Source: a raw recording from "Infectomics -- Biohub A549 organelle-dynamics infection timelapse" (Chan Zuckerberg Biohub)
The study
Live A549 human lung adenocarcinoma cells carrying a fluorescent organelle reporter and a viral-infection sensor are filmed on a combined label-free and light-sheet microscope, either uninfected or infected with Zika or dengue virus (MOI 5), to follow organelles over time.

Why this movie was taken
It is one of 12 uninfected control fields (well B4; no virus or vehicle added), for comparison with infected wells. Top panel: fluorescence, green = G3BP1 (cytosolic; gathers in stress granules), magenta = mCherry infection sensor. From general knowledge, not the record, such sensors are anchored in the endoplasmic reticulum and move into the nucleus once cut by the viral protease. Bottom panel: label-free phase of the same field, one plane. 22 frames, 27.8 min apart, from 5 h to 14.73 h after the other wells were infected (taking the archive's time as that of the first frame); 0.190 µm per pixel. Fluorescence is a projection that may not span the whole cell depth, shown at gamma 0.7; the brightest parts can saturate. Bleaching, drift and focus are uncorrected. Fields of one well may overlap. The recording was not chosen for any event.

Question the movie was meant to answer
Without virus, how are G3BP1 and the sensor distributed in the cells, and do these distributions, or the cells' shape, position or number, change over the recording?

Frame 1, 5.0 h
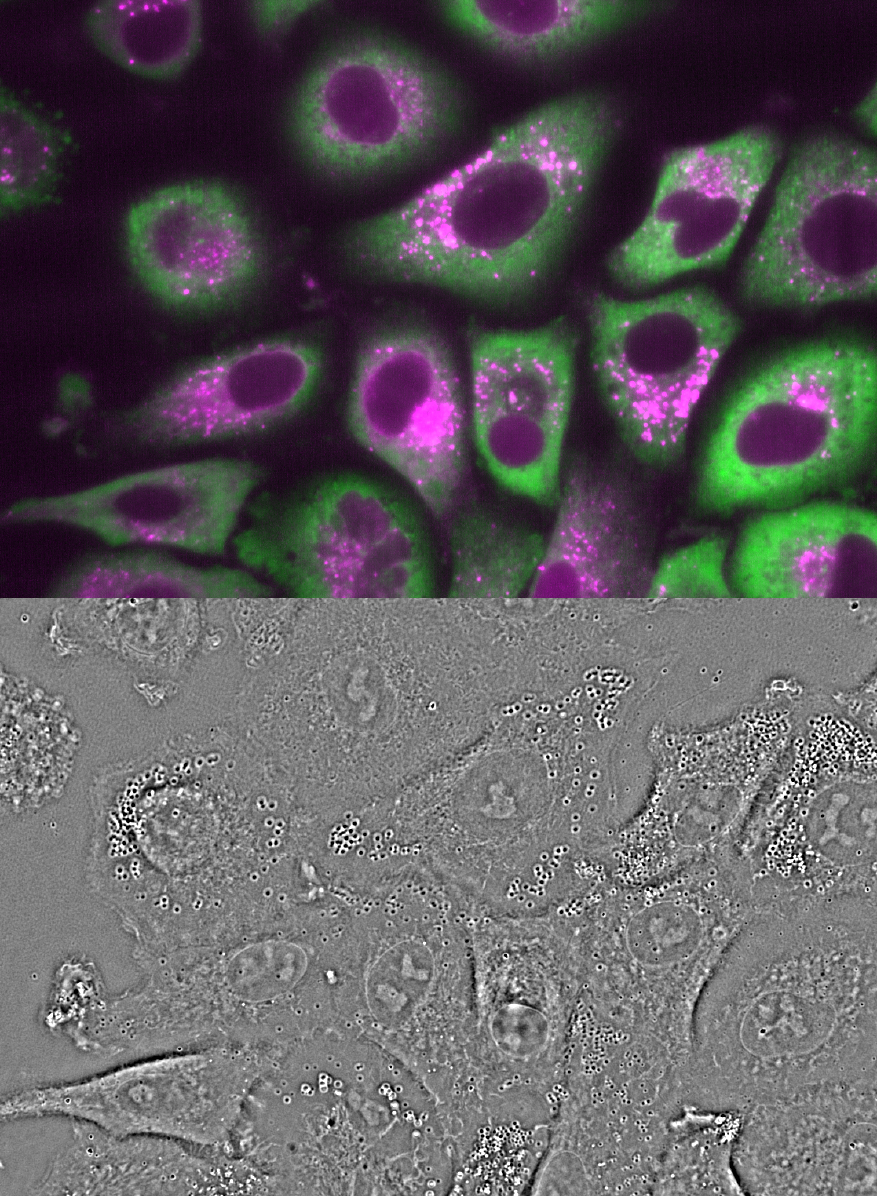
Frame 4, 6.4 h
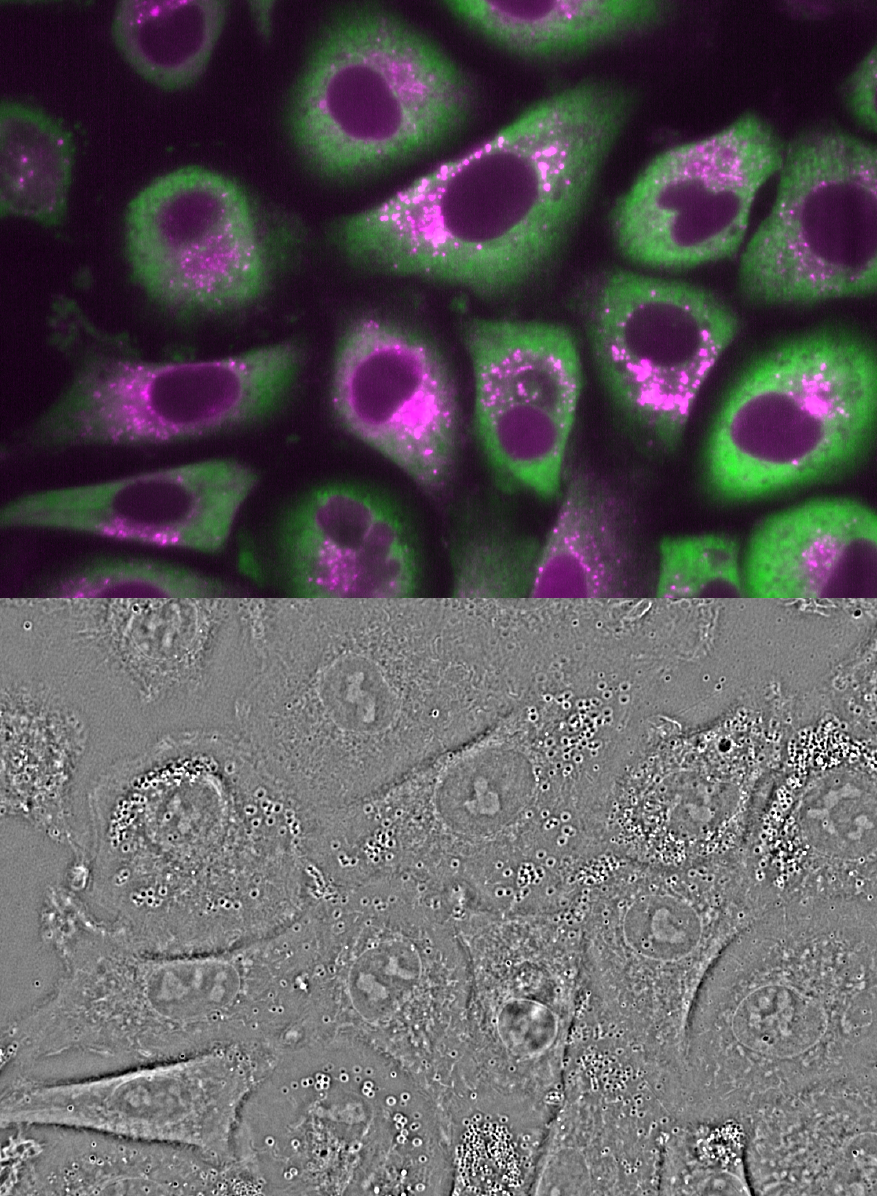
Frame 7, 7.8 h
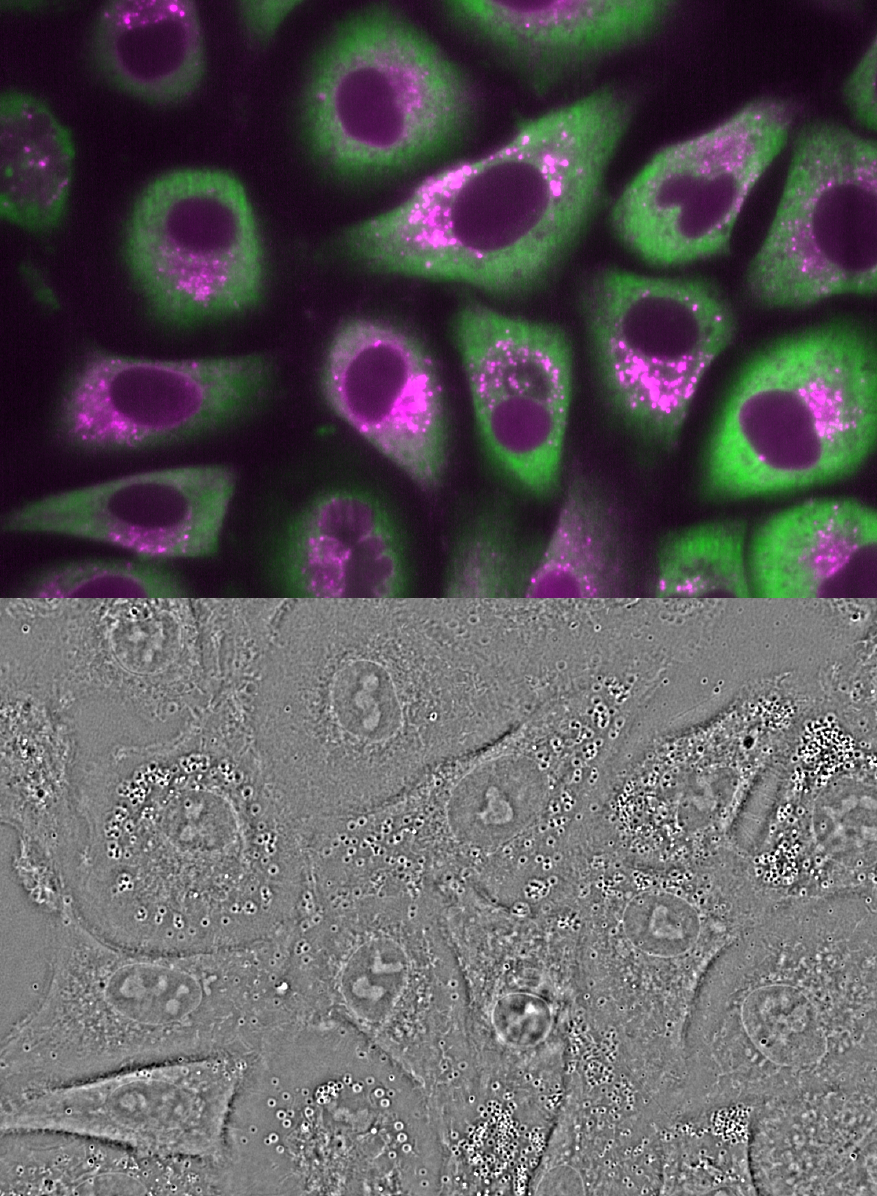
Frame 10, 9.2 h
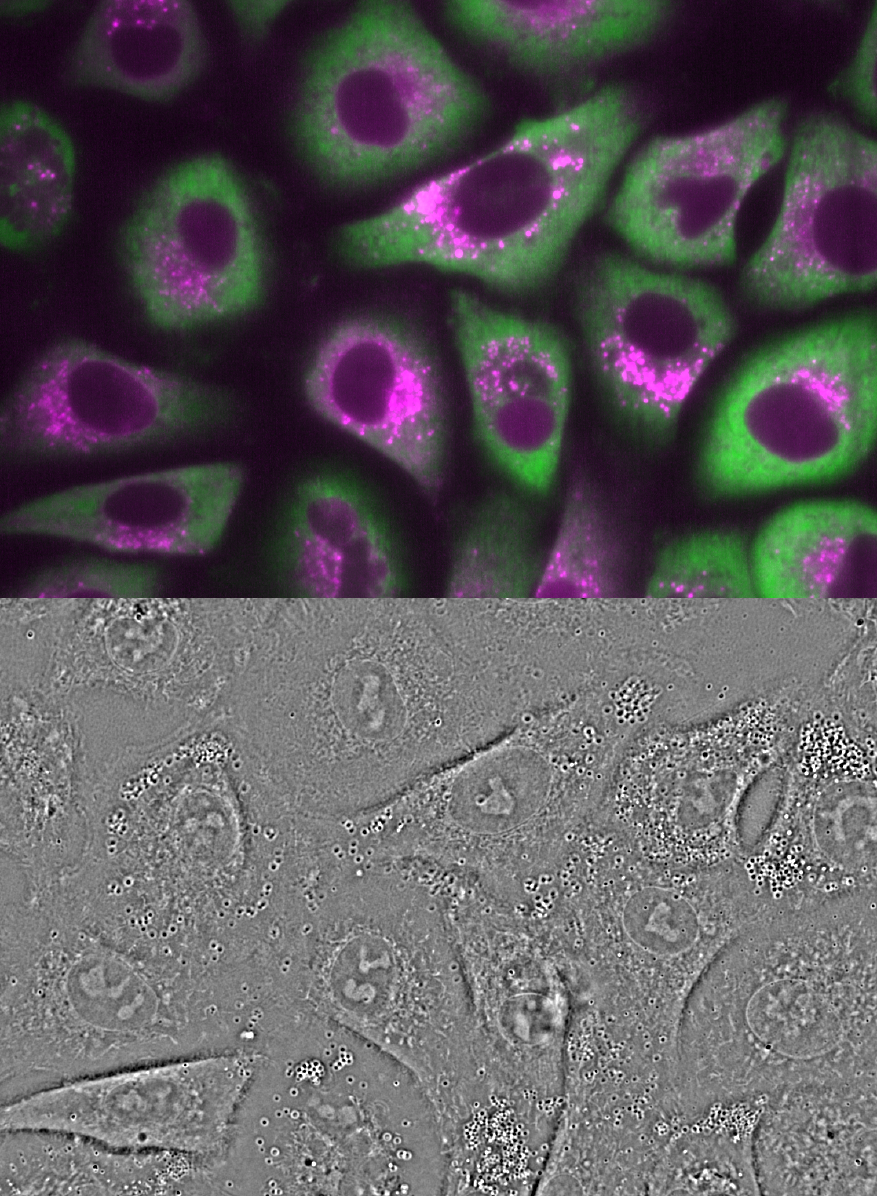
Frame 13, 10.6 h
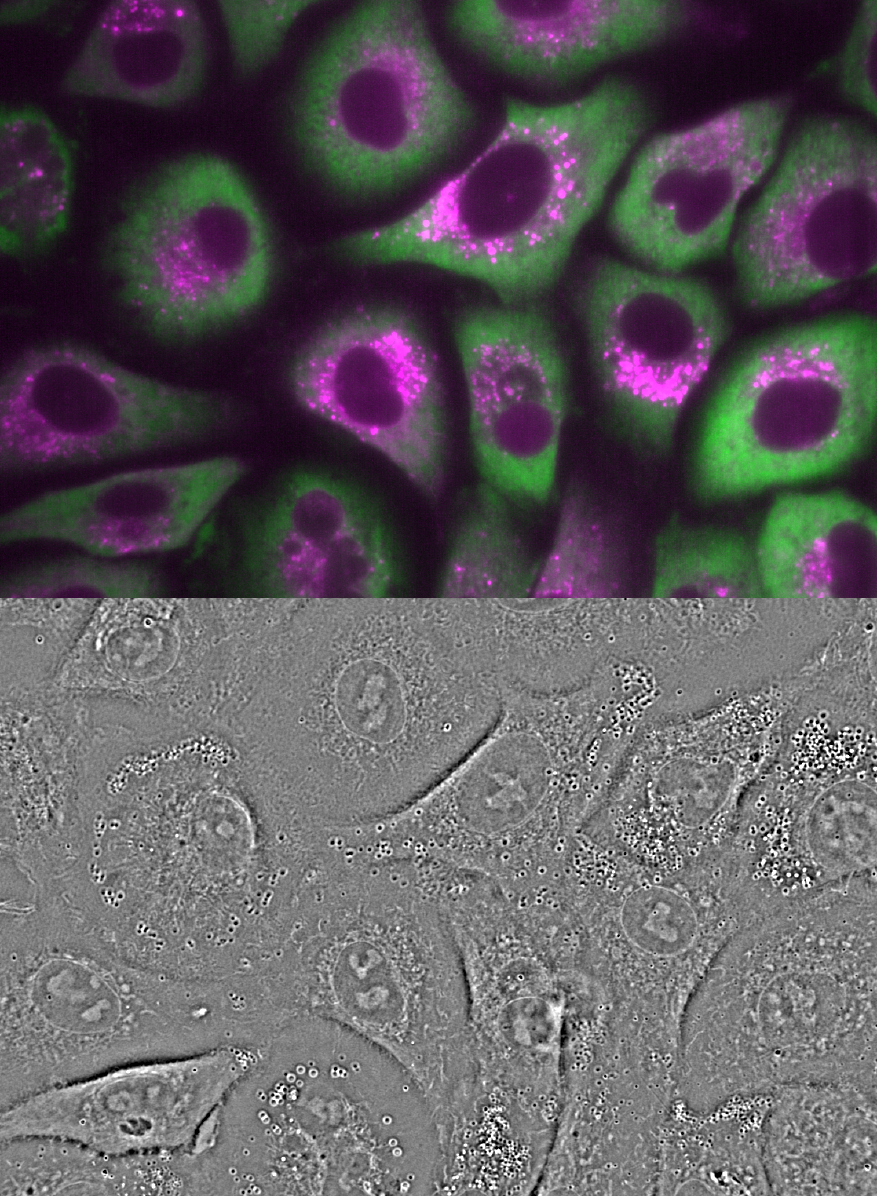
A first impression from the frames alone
A nucleus-sized compartment with sensor-positive contents persists for nearly 10 h and changes in phase contrast. The cell keeps a round, G3BP1-poor compartment pressed against its nucleus in every frame. The compartment holds irregular sensor-positive material and a dense phase core. Late in the movie (clearest at 14.7 h) the core gives way to a more ring-like outline. An ordinary vacuole would probably look empty. An engulfed cell or apoptotic body under slow digestion (efferocytosis or entosis), a giant autolysosome, or a cell lying on top would all fit. The cell neither divides nor dies during this time. The identity is inferred, and a change of focus could explain part of the phase change.

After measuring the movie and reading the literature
A stable ring-shaped zone beside one nucleus
One uninfected cell keeps a 9-micrometre round zone beside its nucleus for almost ten hours, with a shell poor in the green protein and a core of cytoplasm and bright dots; it looks more like the cell's own Golgi and centrosome region than a swallowed cell, but no marker proves this.

In this uninfected field one A549 cell keeps a round zone pressed against its nucleus in 22 of 22 frames. The first reader saw the zone correctly but misread most of the phase image.

What it is cannot be settled here: no Golgi, centrosome, DNA or membrane marker and no z-stack is available.

The zone is a target rather than a sac. Its shell holds a third of the cytoplasmic G3BP1 and its core about half, against a tenth in the nucleus; its diameter is 9.15±0.20 µm, and none of the zone's values drifts over 9.7 h. Sensor puncta crowd around the shell, and a few sit in the core and rearrange. Zone and nucleus turn slowly together.

The reported change from dense core to ring does not belong to the zone: the ring seen at 14.7 h is the cell's own nucleus, present throughout. Phase texture inside the zone does fall, from SD 52 to 27, without a fall in the nucleus, but one plane cannot separate changing contents from changing height.

Was something swallowed? Core and halo, a faint phase rim and falling texture would fit, and the last stage of entosis can exceed 24 h. Against it, core G3BP1 shows no loss, the nucleus is round and no condensed body is seen. One granule, sharp in the plane of the nuclear rim, crosses from 5.9 µm outside the centre to 1.3 µm and goes on to the nuclear rim. It neither stays in the core nor follows the zone, so it may have passed above or below; I count it as weak evidence against a closed vacuole.

Fifteen hand-picked zones beside other nuclei, here and in four other movies, are also G3BP1-poor, at 0.23-0.58 of cytoplasm. This is the usual site of Golgi and centrosome (established knowledge). I infer that this cell shows the same region as a ring, at 0.55, with an engulfed body at 0.2. Two results go against me: only 4 of 15 zones showed any comparable core, and a strict detector followed this target for 21 of 22 frames but nothing in five other movies for more than 12. The cell is therefore unusual. Projection could also add cytoplasm from above or below to the core.

There is no source paper. The nearest opened work describes Golgi rings around pericentriolar endosomes in cytomegalovirus infection. What is left as new is the stability of one ring-like zone in one uninfected cell. The original z-stack with Golgi, centrosome and DNA stains would decide; a continuous membrane around the core would refute my reading.

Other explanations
1. Engulfed cell, entotic remnant or apoptotic body in a vacuole (about 0.2). FOR: core-and-halo geometry, phase rim, falling phase texture, round constant outline; the last entosis stage can exceed 24 h, so persistence does not exclude it. AGAINST: core G3BP1 does not fall; no shrinkage; no condensed body seen in phase; host nucleus round (eccentricity 0.14-0.46), not crescent-shaped; the granule crosses, if it is in the same plane.
2. Giant autolysosome or multivesicular vacuole (about 0.1). FOR: low G3BP1, puncta in the core, round outline. AGAINST: G3BP1 in the core; the shell is not rich in sensor.
3. Ring-shaped micronucleus or second, out-of-focus nucleus (about 0.07). FOR: diffuse sensor in the shell is 0.9-1.4 times nuclear; phase dip and rim resemble the nucleus. AGAINST: shell G3BP1 is three times nuclear, though blur could raise it; puncta inside; no sharp envelope or nucleoli.
4. Cell or debris on top (about 0.03). AGAINST: it would add G3BP1, and no separate outline is seen.
5. Projection or focus artefact (about 0.05 for the zone). AGAINST: same values in 22 frames, visible in green and phase. Projection could mix cytoplasm above or below into the core and so imitate a G3BP1-holding core; focus alone could explain the phase texture change.

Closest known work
Nearest: PMC11853475 (passages opened). In uninfected fibroblast-like cells, recycling compartments gather round the centrosome within the Golgi zone, with late endosomes and lysosomes further out; in cytomegalovirus-infected cells the Golgi forms a ring around a nucleus-sized region. Same: ring layout and puncta arrangement. Differs: the closed ring there is virus-induced and identified; here one uninfected A549 cell without markers. Left as new: the almost 10 h stability of one such ring-like zone, if it is Golgi.
PMC7290758 (passages opened): RPE1; compact Golgi around the centrosome is typical of G1 and spreads in S/G2. Same: juxtanuclear Golgi-centrosome unit. Differs: no G3BP1 exclusion; almost 10 h of compactness would need a long G1 or slow cycle.
PMC5624876 (passages opened): A431/MCF7 entosis; round inner cell in a vacuole, crescent host nucleus, stages of about 1, 7, 3, 3 and over 24 h. Same: long-lived round body. Differs: round host nucleus, no identifiable inner cell.
PMC7822940 (abstract only): the pH of entotic vacuoles drops sharply as the inner cell dies. Differs: pH not measured here; core G3BP1 does not fall.

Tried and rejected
First ring detector: thousands of peaks and many long tracks between cells or in nuclear clefts, so no prevalence. The stricter sector detector finds the target in 21 of 22 frames but also many short tracks, up to 12 frames, in the other movies. A gallery of one B1 movie at frame 2 was blank because of empty frames. My first reading, that the granule enters the core and stays there, failed: it moves on to the nuclear rim and does not follow the zone. The 15 zones of a check were picked by eye.

